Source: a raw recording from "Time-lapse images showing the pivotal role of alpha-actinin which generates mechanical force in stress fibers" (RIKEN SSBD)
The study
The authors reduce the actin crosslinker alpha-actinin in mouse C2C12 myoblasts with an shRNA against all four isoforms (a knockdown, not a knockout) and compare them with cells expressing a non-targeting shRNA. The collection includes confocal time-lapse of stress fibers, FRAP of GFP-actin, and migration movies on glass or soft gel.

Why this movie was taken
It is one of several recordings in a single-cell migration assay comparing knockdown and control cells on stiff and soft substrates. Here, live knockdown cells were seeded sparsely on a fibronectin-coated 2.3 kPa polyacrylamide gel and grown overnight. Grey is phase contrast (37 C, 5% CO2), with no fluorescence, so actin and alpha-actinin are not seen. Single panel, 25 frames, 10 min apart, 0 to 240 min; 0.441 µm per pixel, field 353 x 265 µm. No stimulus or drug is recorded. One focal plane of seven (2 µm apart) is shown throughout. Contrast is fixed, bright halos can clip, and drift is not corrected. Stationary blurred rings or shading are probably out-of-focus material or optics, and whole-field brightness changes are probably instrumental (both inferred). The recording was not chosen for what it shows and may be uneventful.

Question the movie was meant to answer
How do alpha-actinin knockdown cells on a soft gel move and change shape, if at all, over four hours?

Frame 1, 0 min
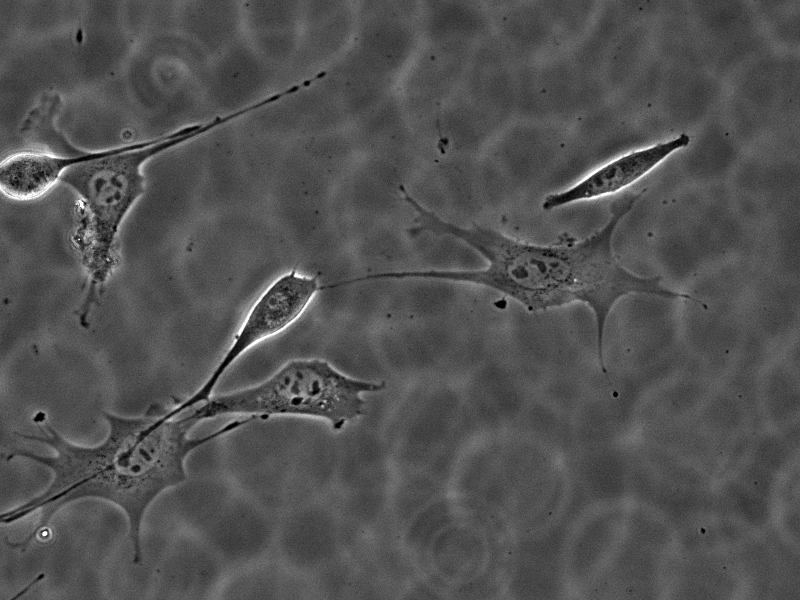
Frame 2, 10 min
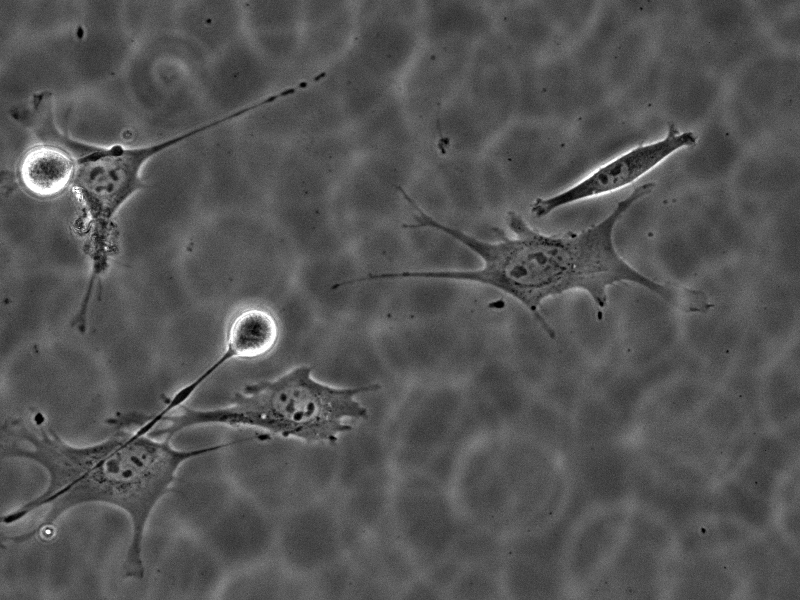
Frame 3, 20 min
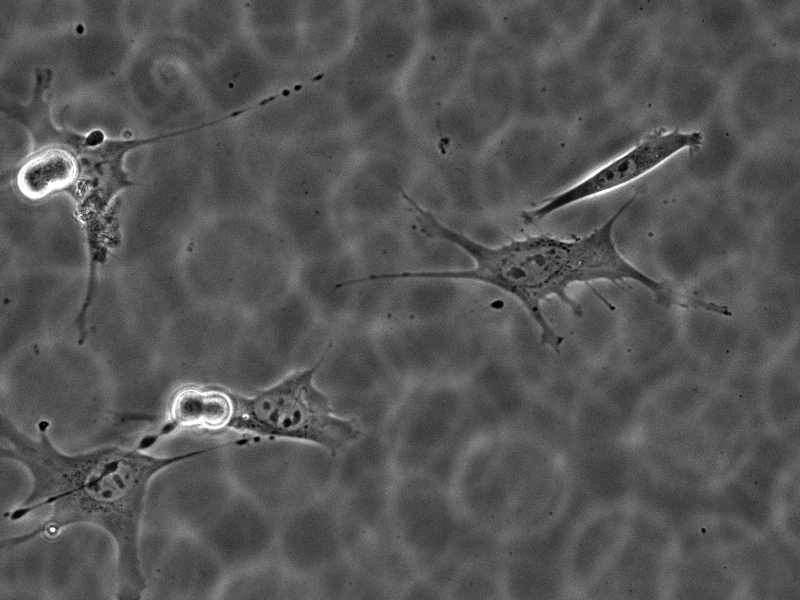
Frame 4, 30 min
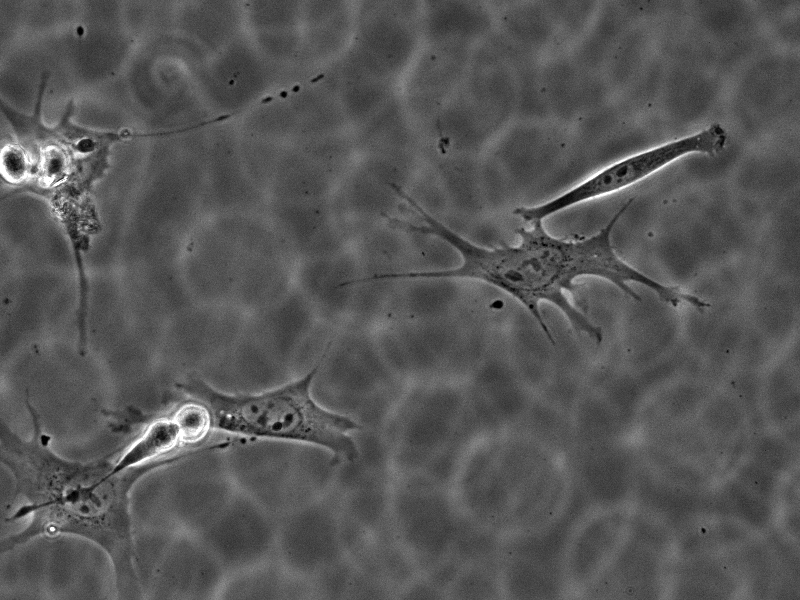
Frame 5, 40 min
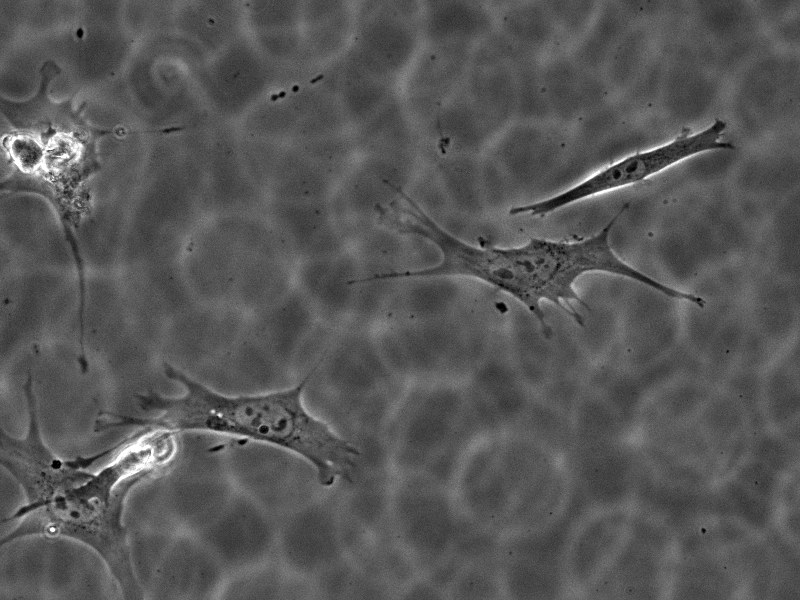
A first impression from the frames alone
Spread interphase-like shape to deep cleavage furrow in about 20 min. At 0 min this cell is an elongated teardrop with what looks like an outlined nucleus. At 10 min it is a smooth sphere, and at 20 min it has a deep furrow between two near-equal lobes. Intact nucleus to cytokinesis usually takes longer than this in cultured mammalian cells. Either mitosis is unusually short, or the cell was already in mitosis and stayed spread, rounding late. Both could matter here: alpha-actinin loss has been reported to speed furrowing in other cells, and weaker cortical crosslinking might delay rounding. The notes follow the rounding but do not ask how short the interval is.

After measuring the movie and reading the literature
Cell probably already dividing when filming began
One cell that seems to go from a resting shape to splitting in two within 20 minutes had probably already entered division, still stretched out, at the first frame, so the movie does not show that its division was unusually fast.

The deciding tests could not be run: there is no DNA or envelope marker, no frame before 0 min, only one of seven planes, and no dividing control cell. What follows is therefore a reading of one cell, checked against four other knockdown events.

What is seen is a division. The cell is an elongated teardrop at 0 min, a near-sphere at 10, deeply furrowed at 20 and two bodies at 30. The background moves no more than 0.2 px, and two spread nucleated cells follow. Plane choice could not produce this.

What is not confirmed is the intact nucleus at 0 min. The teardrop shows mottled texture and a 4 um ring, but no closed outline and no dark nucleoli, whereas flat neighbours show both. A nucleolar-darkness measure gives about -33 against -48 to -65 in three neighbours, but daughter nuclei and two enveloped nuclei elsewhere overlap the teardrop's value. The staging is visual, and a thick, haloed cell in one plane could hide an envelope.

Two of five knockdown events could be followed from before entry. In 0207_11 an envelope with fading nucleoli is present at 130 min and gone at 140 in a still-elongated cell, which is a teardrop at 150 and cleaved at 160. In 0207_12 a nucleus is visible at 40 min, is no longer clear at 50 in a polygonal cell, and a sphere at 60 is followed by a furrow at 70. The second is only probable: a pale oval remains at 50 min, and if it is a nucleus, breakdown to furrow took under 20 min. Otherwise both brackets are 10-30 min. Against uniformly short rounding, an edge-cropped cell in 0207_6 stayed round about 50 min, and the top-left cell of this movie took 20 min from sphere to two bodies.

The nearest opened paper reports that HeLa rounding starts about 6 min before envelope breakdown and lasts about 14 min, so an incompletely rounded cell just after breakdown is expected. Breakdown to nuclear reformation averages 45 min in seven human and mouse lines, a later endpoint. Alpha-actinin depletion is cited as accelerating division, but the original could not be opened, and no control cell divided in the frames viewed. Cause and mechanism are untested.

The likely source, Katsuta et al. 2023, could not be opened; the record describes a migration assay. Best reading, about 75%: this cell was already in mitosis at the first frame and rounded on an ordinary schedule. Nothing new is established.

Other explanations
1. Truly short mitosis caused by alpha-actinin loss (about 7%). For: Mukhina 2007 is cited as showing depletion accelerates division; 2 of 2 bracketed cells finish breakdown to furrow within 30 min, and 0207_12 could be under 20. Against: entry not filmed in the main cell; 1 of 5 knockdown events (0207_6, edge-cropped) stays round at 160-210 min; 0 control divisions, so cause untested.
2. Rounding delayed by a weak cortex (about 10%). For: both bracketed cells are still spread in the first frame without a clear envelope. Against: at 10 min sampling this fits the HeLa schedule; no control.
3. Interphase or early-prophase nucleus really present at 0 min, hidden by the plane or halo, with ordinary fast mitosis not due to the knockdown (about 6%). For: single plane, overlapping nucleolar measure. Against: neighbours in the same frame show nuclei plainly, though they are flatter.
4. Drift, missing frame or another cell (about 2%). Against: shift <=0.2 px, frame differences 8.8-9.6, and the tail links teardrop to sphere.
5. Detachment or death (<1%). Against: two spread nucleated cells follow.

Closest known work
Nearest opened: PMC3763371 (Ect2 and mitotic rounding, HeLa; passages opened): same, rounding straddles envelope breakdown; differs, HeLa, minute-scale fluorescence, no alpha-actinin. What is left as new: nothing established; only the untested question of rounding time in alpha-actinin knockdown myoblasts on soft gel.
PMC5077699 (mitotic duration; passages opened): same, short constant mitosis averaging 45 min; differs, breakdown-to-reformation endpoint and cell types.
PMC2093944 (Mukhina 2007; tried, not in the collection), known only through PMC11467475 (passages opened): overexpression inhibits cytokinesis, depletion accelerates division; differs, a comparison with controls.
PMC11347286 (authors' review; passages opened): same C2C12 knockdown on 2.3 kPa gel; traction and migration in the passages read.
PMC9106588 and PMC10104879 (adhesion loss at mitotic entry; abstracts seen, not opened).

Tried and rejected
Nucleolar-dip measure as a stage clock: -62, -53, -37, -29 through entry in 0207_11, then -64 once rounded (dark granules); -27, -36, -22 in 0207_12, not orderly; overlaps daughters at -33 and -36. Not usable alone. Automatic outlines merged neighbours or tails in the main movie at 0, 20 and 30 min. Top-left pair in the main movie: already thick and haloed at 0, round at 10, elongated at 20, two bodies at 30; entry also before the film, and slower from sphere to two bodies (20 min). 0207_6 edge cell: cropped, so furrow time and even completed division are not shown. Controls: 0207_10 was seen at all 25 frames; 0207_13 only at odd frames, where one cell remains to the end. Glass movies were not offered.

